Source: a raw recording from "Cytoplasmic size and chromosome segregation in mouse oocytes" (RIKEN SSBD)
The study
The authors artificially halve or double the cytoplasm of mouse oocytes, film controls alongside, and ask whether cytoplasmic size affects the spindle, which has no centrosomes, and chromosome segregation in meiosis I.

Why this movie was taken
It is one of many recordings made to compare oocytes of different cytoplasmic size. Whether this oocyte is halved, doubled or control was not recorded, nor was the stage at the first frame. Left panel: confocal fluorescence, maximum projection of 11 planes 4 µm apart; green (EGFP) is probably spindle microtubules and magenta (mCherry) probably chromosomes, both inferred because the archive names no markers. Right panel: transmitted light, middle plane only. Field 53 µm, 0.119 µm per pixel; 200 frames about 5.04 min apart, 0 to 1003 min. Jumps of the whole field are probably the microscope re-centring. Images are smoothed, gamma 0.8, with one fixed contrast per channel, so a weak channel can show mostly background; bleaching is uncorrected. 25 frames are missing and black. Depth is lost in the projection.

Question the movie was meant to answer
How do the spindle and chromosomes behave over time in an oocyte of a given cytoplasmic size, and how does chromosome segregation proceed?

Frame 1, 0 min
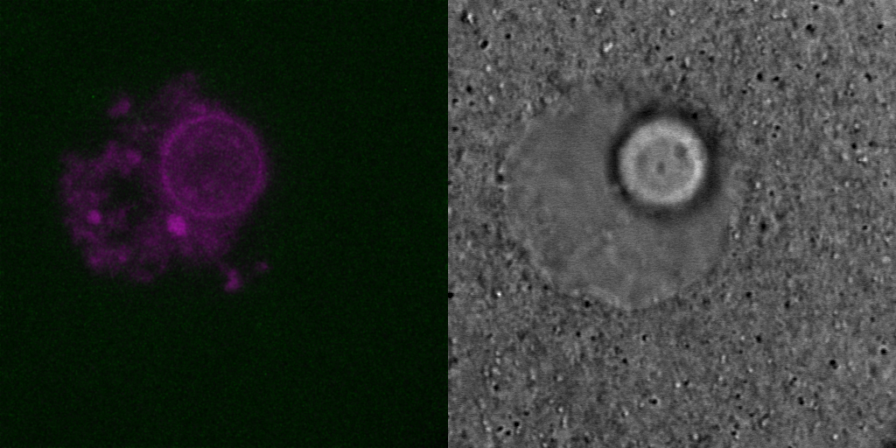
The oocyte is still held in prophase I, with its nucleus, the germinal vesicle, intact. In transmitted light the nucleus is a smooth disc about 27 µm across within granular cytoplasm, and it contains one large, off-centre nucleolus. The presumed chromosome marker forms a rim around the nucleolus, with clumps and strands spread through the nucleoplasm. A rim like this resembles the "surrounded nucleolus" arrangement, which in other work marks fully grown, transcriptionally quiet oocytes able to resume meiosis. The brighter spots are probably condensed heterochromatin, including clustered centromeres. The presumed microtubule marker is near background and shows no spindle, as expected before nuclear breakdown.

Normally, Cdk1 activation dissolves the nuclear envelope and the chromosomes condense into 20 bivalents. With no centrosomes, many acentriolar organising centres and chromatin-driven nucleation build a microtubule mass that gradually becomes bipolar. The spindle then moves to the cortex, and anaphase sends half of the homologues into a small polar body.

The experiment asks whether cytoplasmic volume changes this process, perhaps by setting the supply or dilution of spindle and checkpoint factors. The cell's outline lies largely outside this field, so its size class cannot be judged here.

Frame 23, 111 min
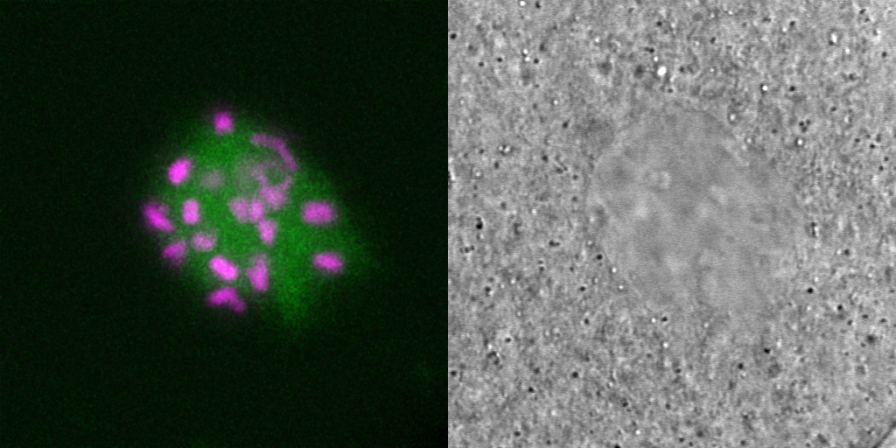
The oocyte has resumed meiosis and is now in prometaphase I, building a spindle without centrosomes. The nucleus is intact but irregular in outline at 55 min. By 60 min its boundary is indistinct and the nucleolus is collapsing, and neither is left by about 70 min, as expected when rising Cdk1 activity disassembles the lamina and nucleolus. The chromatin first gathers into a tangled cluster about 19 µm wide, then resolves by 111 min into some 18 compact bodies, probably most of the 20 bivalents, with some overlapping in projection. One remains long and curved.

The microtubule signal is barely detectable among the chromosomes at 71 min, clear at 91 and strong by 111, fitting chromatin-driven (RanGTP) nucleation plus organising centres. A separate cytoplasmic focus about 20 µm from the chromosomes, visible from 55 to 101 min, may be one such centre; it is gone by 111 min, when the mass has grown toward that side, so it may have joined. As the mass grows it spreads the chromosomes over about 24 µm, many at its edge, and excludes granular organelles. It has no clear poles yet. This behaviour supports the assumed marker identities.

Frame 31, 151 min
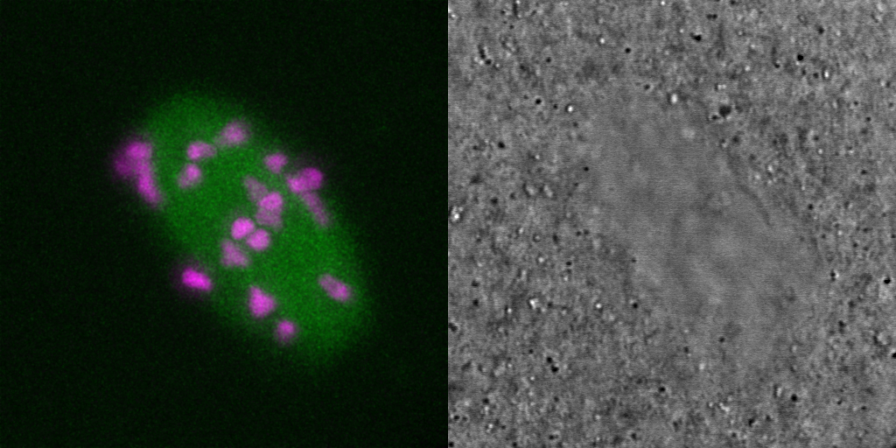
The oocyte is turning its microtubule mass into an elongated, probably bipolar spindle, but the chromosomes are not yet aligned. The mass lengthens from about 25 to 36 µm, mostly by 136 min, and stays about 18–19 µm wide; the organelle-free zone elongates with it. In other mouse oocytes, kinesin-5 and related motors slide antiparallel microtubules apart and sort the organising centres toward two ends. Here both ends stay broad and rounded, so the poles are not focused, and their organising centres cannot be resolved.

The bivalents keep changing position and spread out with the lengthening spindle rather than gathering: by 151 min they occupy about 27 of its 36 µm, against about 17 µm at 111. Several sit on the spindle flanks, including a cluster near one end, and others lie scattered through the middle without forming a band. A few bodies look drawn out at 131 and 136 min, perhaps under microtubule pulling. Scattered bivalents suggest that stable two-pole attachment is still to come.

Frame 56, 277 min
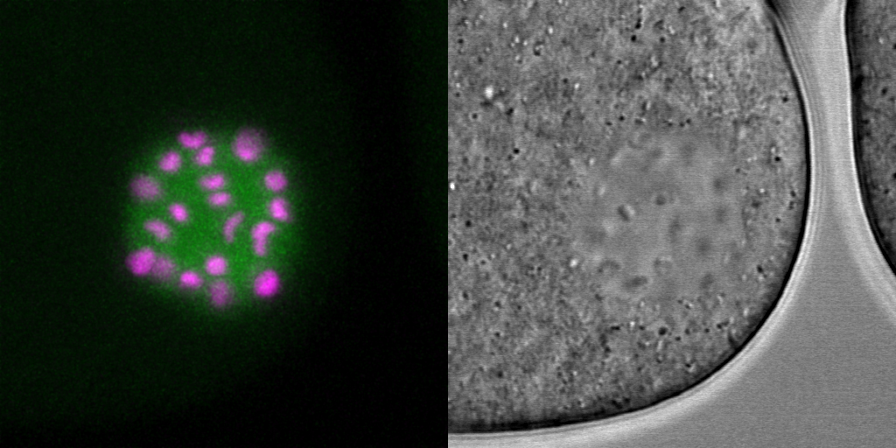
The oocyte brings its spindle to the cortex, gathers most bivalents into an equatorial belt and then, probably, turns the spindle end-on to the viewer. The leading pole lies about 14–16 µm from the nearest visible edge until 161 min, then closes to about 5 µm by 176–181 min, one pole first, and stays there. In other mouse oocytes actin drives such migration; so quick an approach, roughly 10 µm in 20 min in projection, could partly reflect turning of the oocyte.

Between 192 and 237 min most bivalents draw into a band across the spindle, half of them within about 6–8 µm of its length, resembling the prometaphase belt described elsewhere. One remains beyond the trailing pole, with a second on the flank near it by 227 min.

Between 237 and 257 min the profile changes from about 33 by 21 µm to a disc about 21 µm across, close to the spindle's width. About 19 bivalents now encircle and fill this disc, and many lie in the single transmitted-light plane. This fits a view down the pole axis onto a broad belt, although true spindle shortening cannot be excluded. The spindle may have rotated, or the whole oocyte may have rolled. Projection now hides whether the stragglers have aligned. No segregation is visible.

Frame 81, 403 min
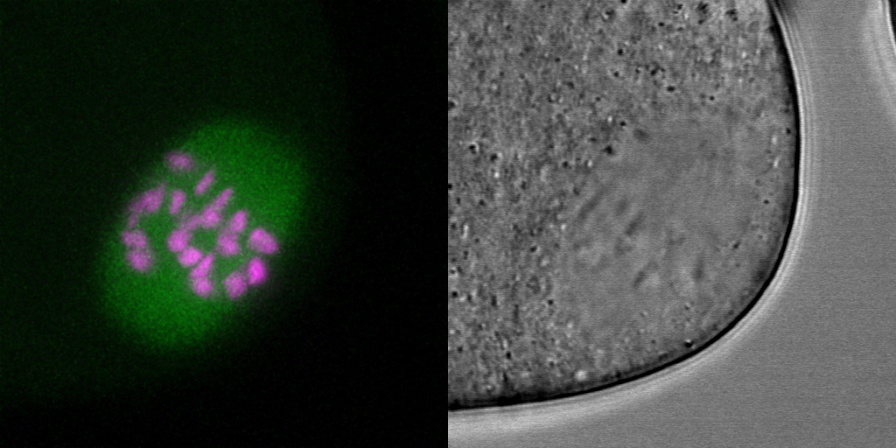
The oocyte has brought its bivalents to the spindle equator, an arrangement close to metaphase I, but has not begun anaphase. Between 297 and 363 min the spindle turns back to a side-on view, its profile lengthening to about 28 µm while staying about 20 µm wide. This supports the earlier end-on reading. The spindle does not regain the 33 µm it had before turning, although the thin bivalent band shows it is now nearly side-on, so it has probably also shortened by a few micrometres as the bivalents aligned.

By 338–368 min the bivalents occupy a band roughly 7–8 µm thick across the middle. Several are drawn out along the spindle axis, as expected when kinetochore fibres pull homologues toward opposite poles while chiasmata hold them together. No bivalent lies beyond a pole, so the earlier stragglers have probably joined. By 403 min the band looks deeper, about 11 µm, and partly open, which could be a plate seen obliquely or bivalents still shifting.

The spindle lies close to the surface, with both ends about 4–5 µm from the visible edge. It therefore appears broadly parallel to the cortex rather than pole-first, though depth is hidden. The oocyte may be waiting for checkpoint silencing and APC/C activation.

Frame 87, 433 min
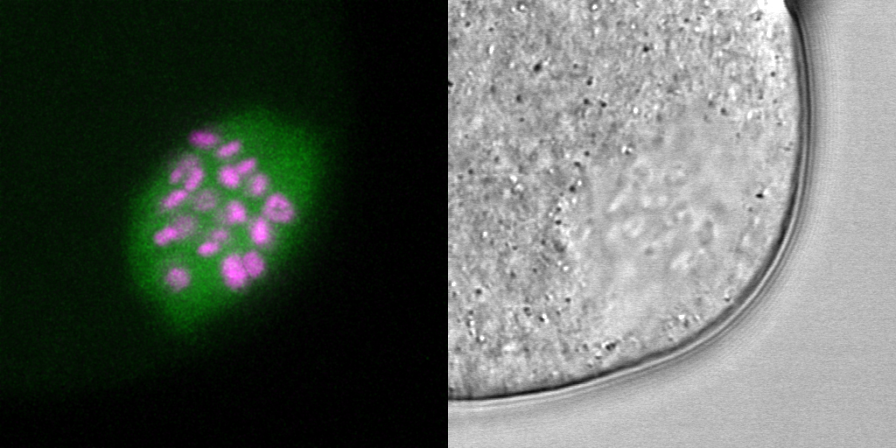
The oocyte holds most of its bivalents in a broad equatorial belt while the spindle probably rocks relative to the viewer; anaphase has not begun. The belt opens into a field about 18 µm across at 408–413 min, narrows to an oblique band about 11 µm deep by 428, then reopens by 433. Neighbouring bivalents largely keep their order, so tilting of the spindle or the whole oocyte fits better than repeated scattering, and favours the oblique-plate reading at 403 min. One rounded bivalent stands out at the belt's edge toward one pole from 423 min, and by 433 lies about 9 µm from the spindle centre and nearly 5 µm from its nearest neighbour, so alignment is not complete.

About 19 bodies are countable at 408 min, with no separation into two sets. Several look drawn out along the spindle axis at 423–428 min, as expected under two-sided kinetochore tension. At least one looks like a ring at 433 min, probably homologues joined by two chiasmata, so cohesin on the arms has probably not yet been cleaved.

The spindle stays roughly 4 µm from the visible cortex, consistent with checkpoint-restrained APC/C, though neither is measured here.

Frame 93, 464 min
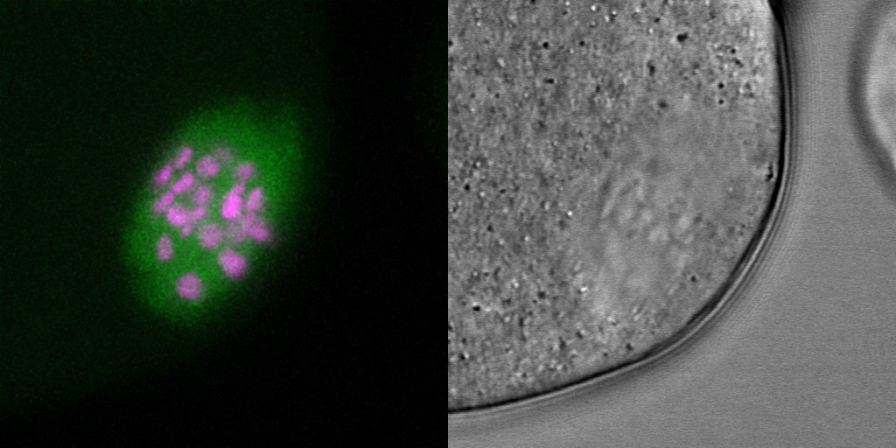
The oocyte remains before anaphase, with most bivalents held near the spindle equator and one lying well off it. By 449 min most form an oblique band across the spindle, several drawn out along its axis, leaving the pole nearer the cell's side clear. The rounded bivalent already at the belt's edge at 433 min sits apart toward the opposite pole, about 10 µm from the spindle centre and still about 5–6 µm from its nearest neighbour at 464 min.

The lone bivalent's separation changes little overall, and the belt opens again after 449 min, so continued spindle tilting explains much of the movement. A persistently polar bivalent suggests unbalanced or incorrect kinetochore attachment, although a tilted belt in projection could exaggerate its offset. In other mouse oocytes, a misaligned bivalent does not always block the first division (PMC3898714), so this one could risk mis-segregation.

No homologue sets separate, and the spindle remains about 4 µm from the cortex.

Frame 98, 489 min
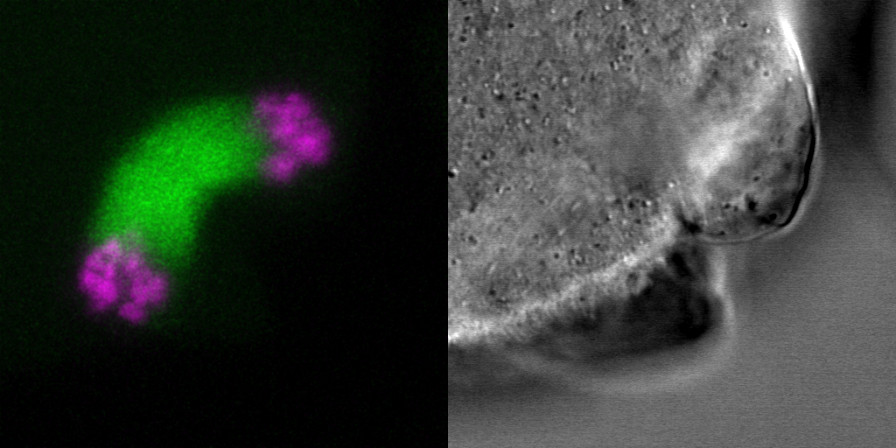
The oocyte enters anaphase I: it segregates its homologues and starts dividing its cortex. At 469 min the bodies are smaller and more numerous, perhaps the first homologues coming apart. By 474 min two sets lie about 16 µm apart, reaching about 25 µm by 484 and 27 µm by 489 min, so most separation is fast. APC/C has probably activated separase, which cleaves arm cohesin. No laggard or bridge is visible, and the off-equator bivalent did not block anaphase; whether its homologues segregated correctly cannot be told.

Microtubules flank both sets at 474 min, but by 484 min they form a dense midzone with the chromosomes at its ends. The chromosomes have therefore reached the poles, while antiparallel sliding probably drives further elongation.

Two cortical bulges appear, one over a chromosome set and the other, less clearly, toward its partner, with a notch between them. This fits a cortex-parallel spindle, since chromatin (Ran-GTP) remodels nearby cortical actin. The spindle bends around the notch, probably an ingressing furrow. No polar body has separated.

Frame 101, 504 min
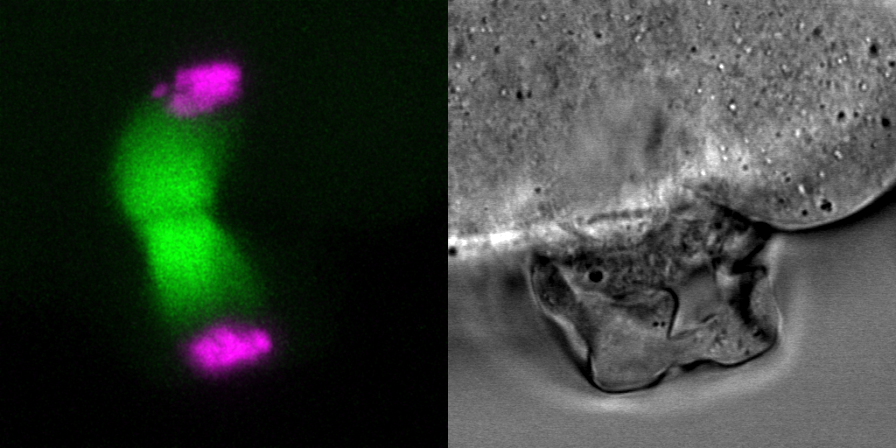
The oocyte breaks the symmetry of its division and extrudes one homologue set into a forming polar body. The spindle began nearly parallel to the cortex but swings close to perpendicular, more than whole-cell turning alone explains. By 494 min one set lies within the enlarging, folded protrusion. The bulge over its partner flattens into the oocyte contour by 504 min, so that initially clearer bulge was transient, and its set is retained. In mouse oocytes dividing in meiosis II, furrow contraction pulls inward while RanGTP and Cdc42 polarise the cortex over both sets; this rotates a parallel spindle, and the bulge over the retained set collapses (PMC8448345). A similar process probably acts here in meiosis I.

The sets move from about 27 to 31 µm apart and compact, consistent with slower spindle elongation. At 499 min a thin, dim band crosses the midzone; by 504 min the spindle is waisted there, level with the protrusion's base. This probably marks an emerging midbody, whose packed antiparallel overlap can exclude the marker, while the furrow squeezes it. Microtubules still span the neck, so abscission is not shown. A small chromatin body beside the retained set could be a stray chromosome or a projecting arm.

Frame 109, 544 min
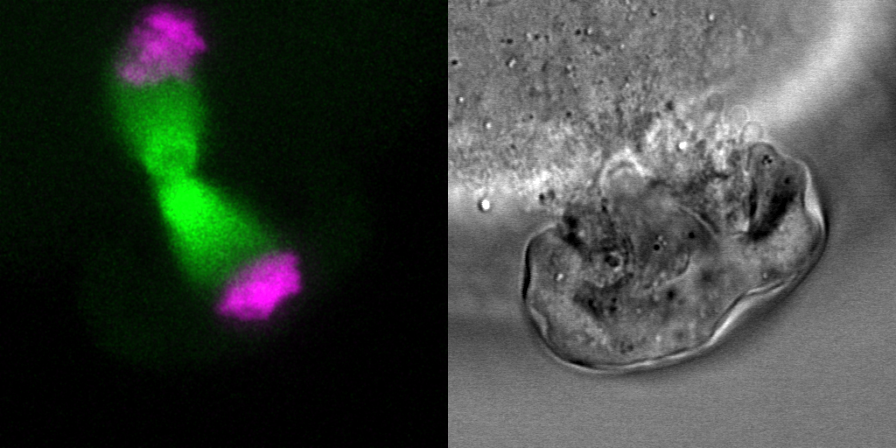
The oocyte is now squeezing the neck of its polar body, having paused in moving its chromosomes apart. The two homologue sets stay about 30–32 µm apart, so spindle elongation is not continuing, while the microtubule waist narrows from roughly 9 to 5 µm, gradually and little further after 534 min. This fits an actomyosin ring compressing the midzone into a midbody. A dim band persists at the waist, supporting marker exclusion from the packed overlap; a ring-like outline appears just on its oocyte side at 544 min. Each half-spindle flares from waist to chromatin, suggesting bundling at the neck. Microtubules still connect both sides, so abscission is not shown.

The polar body stays folded and keeps changing shape between frames, suggesting bleb-like cortical remodelling as cytoplasm and granules fill it. It spans some 36 µm in this plane, which seems large.

Both chromosome sets broaden after their compaction at 504–514 min, the retained one more, from tilting or loosening. The small body beside it is no longer separate by 519 min, favouring a projecting arm or a chromosome that rejoined.

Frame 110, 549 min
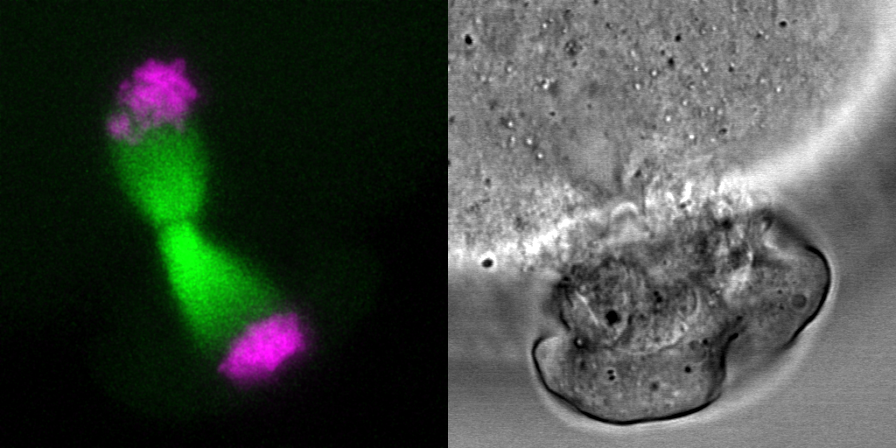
The oocyte keeps its polar body attached by a narrow neck, while the polar-body cortex folds again. A deep cleft now divides the protrusion into two lobes. Renewed actomyosin contraction could fold it this way, although the transmitted-light focus may also have shifted, exposing a different section of an already lobed body.

The homologue sets are now about 32.6 µm apart, up from 31 µm at 544 and just under 30 at 534 min, so slow separation may have resumed after its pause. The waist stays between 4 and 5 µm, without clear further constriction. Microtubules abut at the waist across a thin, dim line, and the ring-like outline is gone from view. They are densest just on the polar-body side, perhaps from tighter bundling there. Continuity across the waist still argues against completed abscission.

The retained set shows a small lobe at its spindle-facing edge. This may be the earlier small body, favouring a loosely packed chromosome or projecting arm over a lost one.

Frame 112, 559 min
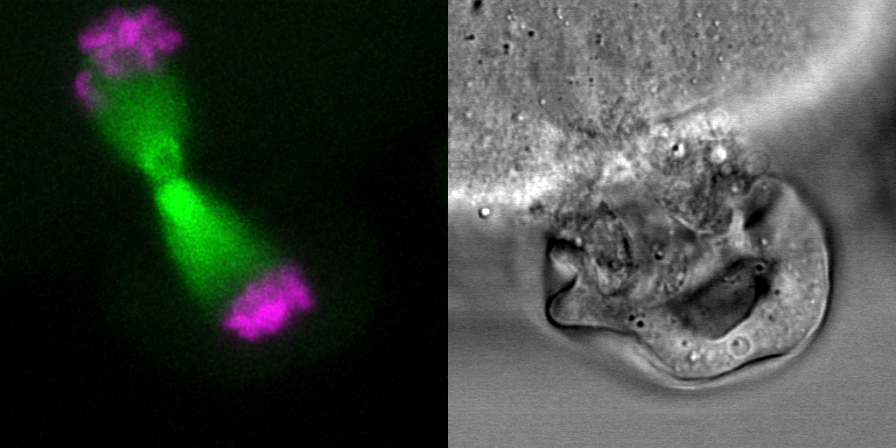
The oocyte's polar body is still contracting and refilling, while the microtubule bridge to it persists. The cleft between the two lobes disappears by 554 min as the cortex bulges outward, and by 559 min a new notch forms on the opposite flank, with a dark internal pocket. Such rapid reversal suggests uneven actomyosin tension and cytoplasm flowing between bleb-like lobes, though focus may contribute.

The homologue sets continue to part, measuring about 34 µm at 554 and 35 µm at 559 min. The steady rise since 534 min makes a real late stretching likelier than a chance tilt, and most of the latest gain lies in the oocyte-side half-spindle. A ring about 4–5 µm across reappears on the oocyte side of the dim line, so it is probably not just that line seen obliquely. In other mouse oocytes the midbody is asymmetric, with oocyte-side microtubules ending in a ball and polar-body-side ones in a socket (PMC10654508); the ring may be that ball in projection. Abscission is not shown.

The retained chromatin looks looser. Its small lobe lies apart again, on the spindle flank, making a displaced chromosome more plausible than I judged earlier.

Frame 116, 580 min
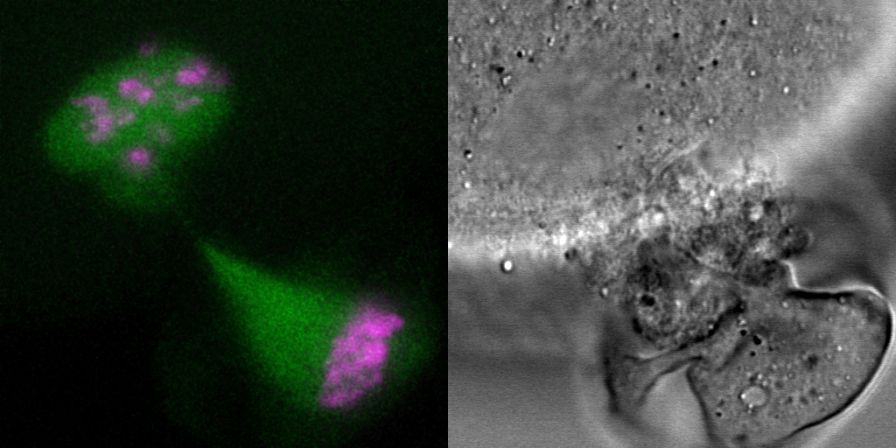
The oocyte is dismantling its meiosis I midzone and starting to build a meiosis II spindle around the retained chromosomes. The microtubule waist thins from about 4 µm to a fine thread by 570–575 min, and the ring-like structure disappears by 570. By 580 min only a faint trace crosses the gap. This fits midzone disassembly, but a membrane bridge may remain, so abscission is still not shown. The sets are now about 39 µm apart.

By 575 min, microtubules envelop the retained chromosomes instead of lying only on their neck side. They form an oval about 23 µm long by 580, with a matching organelle-free zone. The chromosomes, probably dyads, loosen into separate bodies without visible nuclear reformation. Renewed Cdk1 activity and chromatin-driven nucleation probably underlie this. The flanking body appears to enter the oval, so it was probably not lost.

The polar body differs: its chromatin remains a compact plate and its microtubule cone dims, while its lobes keep reshaping.

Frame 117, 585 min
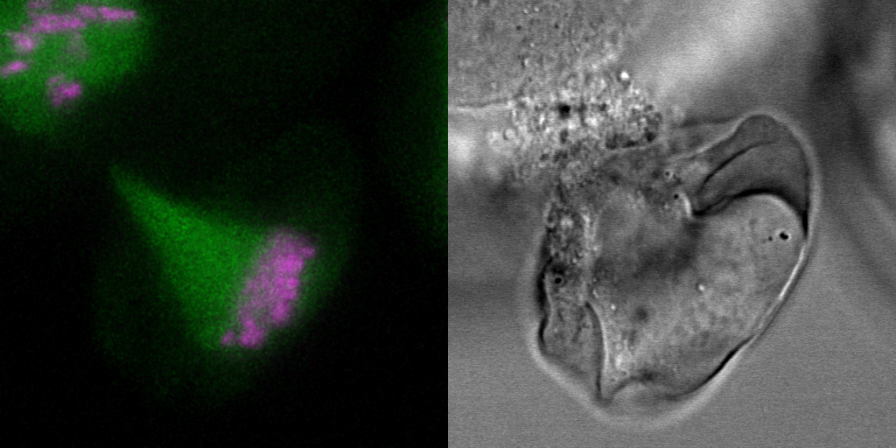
The polar body remains the most changeable part of the system, and the oocyte's new meiosis II spindle persists, though only part of it is now in view. A smooth outer contour encloses clear, granule-poor pockets around a granular main lobe. Faint diffuse marker signal reaches roughly to this contour, so the pockets are probably cytoplasm-filled blebs, where membrane has lifted away and fluid has entered ahead of organelles. Some of the clefts I described may therefore be bleb boundaries. A blurred arc was already present beyond the main lobe at 580 min, so changed focus may have revealed an existing bleb. The body spans about 33–36 µm including the pockets, again large.

The faint microtubule trace across the gap is no longer discernible, fitting completed midzone disassembly, but not proving abscission. The cone stays about 23 µm long, and its chromatin remains a plate with a bumpier edge. The retained chromosomes stay separate within their microtubules, with no clear alignment or further separation from the polar set.

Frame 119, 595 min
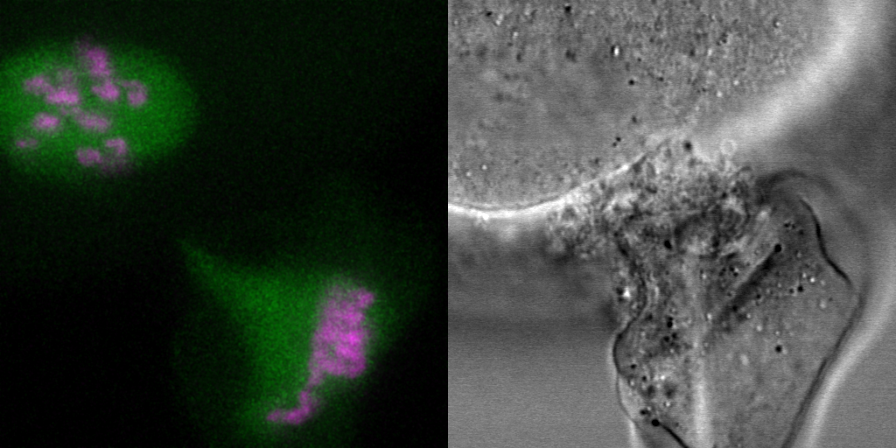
The oocyte and its polar body are diverging: the oocyte keeps building its meiosis II spindle, while the polar body's chromatin begins to lose its plate-like order. From 585 to 595 min, small lumps at one end of the polar plate draw out into a tail about 9 µm long, joined to the plate by a thin link. Chromosomes may be peeling away as the dimming microtubule cone loosens its hold, or cytoplasmic movement may drag them. Tilt alone would not readily create the narrow link.

The oocyte's spindle, better seen as the field shifts, is an oval at least 23 by 17 µm, lying parallel to the cortex about 3 µm beneath it. Around ten or eleven chromosome bodies are scattered through it, without an equatorial plate or focused poles, as in early meiosis II assembly. Fewer than 20 are countable, probably from overlap and cropping.

The polar body's cortex refolds again. The oocyte's edge looks smooth up to the granular junction, but abscission remains unproven.

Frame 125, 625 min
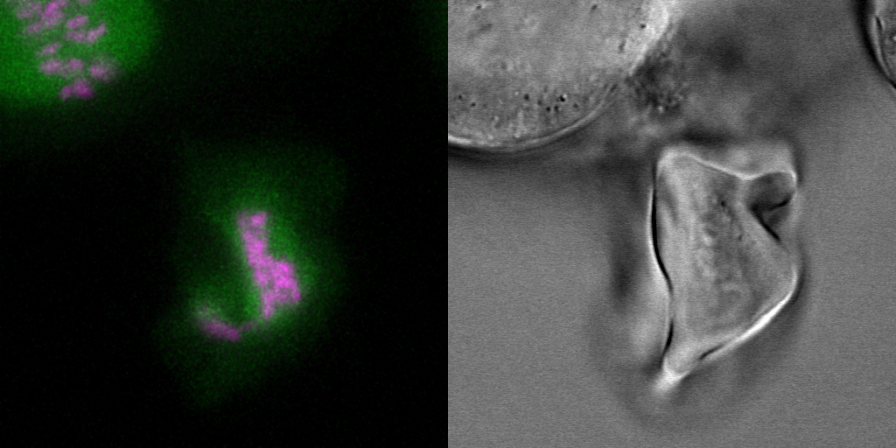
The oocyte is gathering its chromosomes toward the equator of the meiosis II spindle, while the polar body loses its microtubule cone. Scattered at 600 min, the oocyte's chromosomes form a band about 8 µm deep across the middle of the 24 µm spindle by 615–620 min. Its broad, rounded ends resemble those of the meiosis I spindle, and kinetochore attachment and motor-driven congression are probably under way. At 625 min the band looks wider, and the spindle is cropped, so a settled metaphase plate is not established.

In the polar body, the cone's tip toward the oocyte fades through 620 min. By 625 diffuse signal fills the polar body, probably largely unpolymerised tubulin, with denser signal hugging the chromatin that is probably a few remaining microtubules. Its chromatin stays condensed but reshapes into an uneven rod. The chromatin tail persists without steadily lengthening, making continued microtubule pulling less likely.

By 620 min the polar body shows a smooth edge facing the oocyte, and the granular junction recedes. Separation looks likelier, but a changed focal plane could hide a remaining bridge.

